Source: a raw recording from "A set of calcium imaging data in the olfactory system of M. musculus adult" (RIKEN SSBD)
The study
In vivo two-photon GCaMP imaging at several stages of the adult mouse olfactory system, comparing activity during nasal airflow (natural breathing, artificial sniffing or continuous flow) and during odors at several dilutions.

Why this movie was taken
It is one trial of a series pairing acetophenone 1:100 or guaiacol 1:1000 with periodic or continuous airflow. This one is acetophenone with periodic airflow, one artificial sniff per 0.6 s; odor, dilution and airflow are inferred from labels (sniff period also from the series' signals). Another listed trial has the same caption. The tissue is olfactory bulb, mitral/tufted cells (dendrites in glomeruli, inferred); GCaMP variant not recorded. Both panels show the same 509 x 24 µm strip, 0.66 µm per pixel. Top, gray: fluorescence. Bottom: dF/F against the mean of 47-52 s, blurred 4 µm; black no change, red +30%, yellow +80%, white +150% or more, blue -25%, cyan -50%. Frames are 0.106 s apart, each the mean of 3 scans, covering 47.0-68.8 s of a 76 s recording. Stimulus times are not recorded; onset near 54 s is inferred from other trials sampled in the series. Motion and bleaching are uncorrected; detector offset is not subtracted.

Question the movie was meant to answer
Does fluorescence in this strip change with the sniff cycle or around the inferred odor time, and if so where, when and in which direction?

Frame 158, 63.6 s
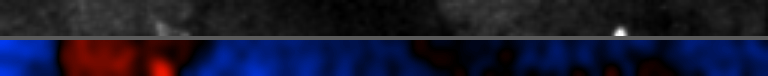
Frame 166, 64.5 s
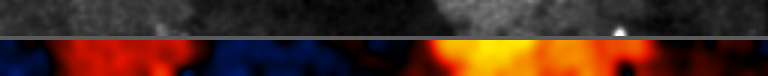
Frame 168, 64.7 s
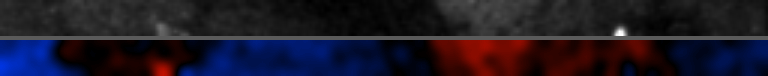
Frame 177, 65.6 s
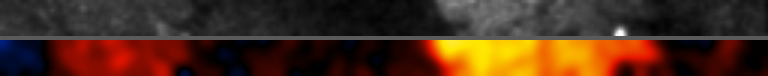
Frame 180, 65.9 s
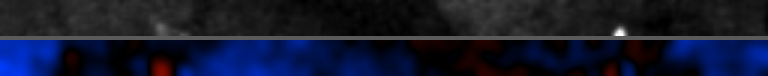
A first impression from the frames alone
Airflow response of one territory stays enlarged for seconds after odor, nearly matching its odor response. Seen: before odor this patch cycled about -20% to +20% with each sniff. After odor it misses two sniffs, then cycles from about baseline to +70% (locally +80%) from 63.8 s to the end, close to its +80-90% odor peaks. Other territories do not swing more, so stronger airflow alone is unlikely. The earlier notes record the same rebound in a second acetophenone trial and a guaiacol trial, but no sniff-paced rebound under continuous airflow. Inference: either a lasting, glomerulus-specific rise in gain (sensory recovery, disinhibition) or a high-affinity glomerulus detecting residual odor. A plateau of about 5 s without decay makes simple odor washout less likely but does not exclude it.

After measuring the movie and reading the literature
One patch's sniff response doubles after odor
In four of four trials with rhythmic airflow, one patch of a mouse's olfactory bulb, probably a single glomerulus, fell nearly silent for one or two sniffs after a six-second odor and then responded 1.6 to 2 times as strongly to each sniff until the clip ended, while its neighbors did not; whether the nose or brain had become more sensitive or faint odor remained was not tested.

What is missing comes first: no blank valve trial, odor detector or airflow trace exists here, so the cause is untested. What is seen is clear. Glomeruli can be driven by airflow alone (a check cites this), and before odor every territory in this strip rises and falls with each artificial sniff. From about 54.6 to 60.5 s most are strongly driven by odor.

In 4 of 4 periodic-airflow trials, one patch between an oblique dim gap and a compact bright body then shows an enlarged sniff response. In the main movie its swing is 0.69 F0 before odor, 1.44 during and 1.40 after, following two nearly absent sniffs. The ratio to pre-odor swing is 1.99 and 1.99 after acetophenone and 1.73 and 1.60 after guaiacol. The dF/F panel gives the same result. The change fills a block about 160 µm long; in the main movie all other bins stay at 0.7-1.1. In 0 of 2 continuous-airflow trials is there a sniff-paced rebound. Pre-odor swings are equal across trials, so it is temporary. All movies show one field, probably one mouse.

Averaging three scans and the narrow excerpt are the same before and after, so they cannot create a local doubling, but they hide most of the patch and anything after 68.8 s. Slight dimming of the bright body in four other movies suggests small focus changes; the main movie is stable.

Two explanations remain about equal. Residual odor (43%) fits a sensitive glomerulus answering both odors, its small swing during guaiacol and a decline of 2-4% per second. A lasting gain increase (42%) fits the near-uniform multiplication and, after acetophenone, a phase that returns to within 1-6 ms of airflow timing, 75-81 ms behind the odor response, without drifting. Neither phase result decides: two neighbors have equal odor and airflow phases with acetophenone, and the 25-35 ms delay after guaiacol is shared by two suppressed neighbors. Altered airflow (12%) would have to affect only this patch. Simple release from neighbors' inhibition is unlikely, since neighbors B and C are more suppressed after guaiacol, where the gain is smaller.

The likely source, Iwata et al. 2017, was not available and may plot these traces. The nearest paper opened, PMC13066794, reports persistent but inverted post-odor activity; this patch is excited both during and after odor. A blank valve trial with a photoionisation detector at the nostril, then imaging of sensory axon terminals in the patch, would separate the explanations.

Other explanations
1. LASTING GAIN INCREASE of the airflow response, in sensory neurons or the glomerulus: about 42%. For: near-uniform multiplication of the same map (r = 0.96-0.97, 4 of 4 trials); airflow phase kept after acetophenone (2 of 2); near-silence, then a steep rise over a few sniffs to a near-plateau; sniff-paced only when airflow is. Against: no blank trial or detector trace; phase 25-35 ms later after guaiacol (2 of 2); phase agreement is not diagnostic, since A and B have equal odor and airflow phases with acetophenone; odor-driven territory B shows no gain (about 0.8x and 0.5x).

2. RELEASE FROM NEIGHBORS' INHIBITION, a subtype of 1: about 10%, included in the 42%. Against: neighbors B and C are more suppressed after guaiacol, where the gain is smaller (1.60-1.73 versus 1.99); neighbor C recovers from 0.16 to 0.43 F0 in 108 while the patch stays near 1.4.

3. ALTERED AIRFLOW after the valve closes: about 12%. Against: F swings 0.41-0.48 F0 after versus 0.47-0.49 before acetophenone, and A, B and C do not swing more. Not excluded if only this patch is steeply flow-dependent.

4. IMAGING OR DISPLAY ARTEFACT: under 3%. Both panels agree; main is stable.

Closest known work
NEAREST OPENED: PMC13066794 (passages): mouse mitral/tufted glomerular imaging, acetophenone in its panel; post-odor activity persists for tens of seconds and is anticorrelated with the odor response; PID checked odor offset. Same: lasting post-odor after-effect in glomeruli. Differs: awake mice, no sniff-by-sniff gain in passages read, and the patch here is excited both during and after odor. Left as new, if residual odor is excluded: a 1.6-2x sniff-paced enlargement in one patch after a pause, with airflow phase kept after acetophenone.
PMC13116878 (passages): glomerulus-specific basal and airflow-driven activity; cites Iwata 2017. No enlarged post-odor airflow response in passages read.
PMC3578271 (passages): transient OFF responses in juxtaglomerular neurons; no sniff-paced swing for seconds in passages read.
PMC8059884 (passages): some glutamate signals return slowly to baseline after odor; no pause followed by a doubled response in passages read. Cites Patterson 2013 and Matsumoto 2009, not read.
PMC5719977 (one passage): no relevant passage found; its abstract reports mitral adaptation to background odor.
PMC4585128 (not opened, abstract): habituation after long odor, opposite in sign.

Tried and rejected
Global stronger airflow (other territories do not swing more). Drift, focus, bleaching, duplicates and saturation as cause. Spill from a neighbor (no neighbor carries such a swing). Gamma or contrast of the gray panel (dF/F panel agrees). Simple release from neighbor inhibition. Carry-over into the next trial. Guaiacol phase delay as specific evidence for residual odor: rejected as specific because B and C share it. Phase with a nominal or window-fitted period was replaced by a period fitted per trial on A and F; this assumes A and F keep their phase. Ten literature searches.

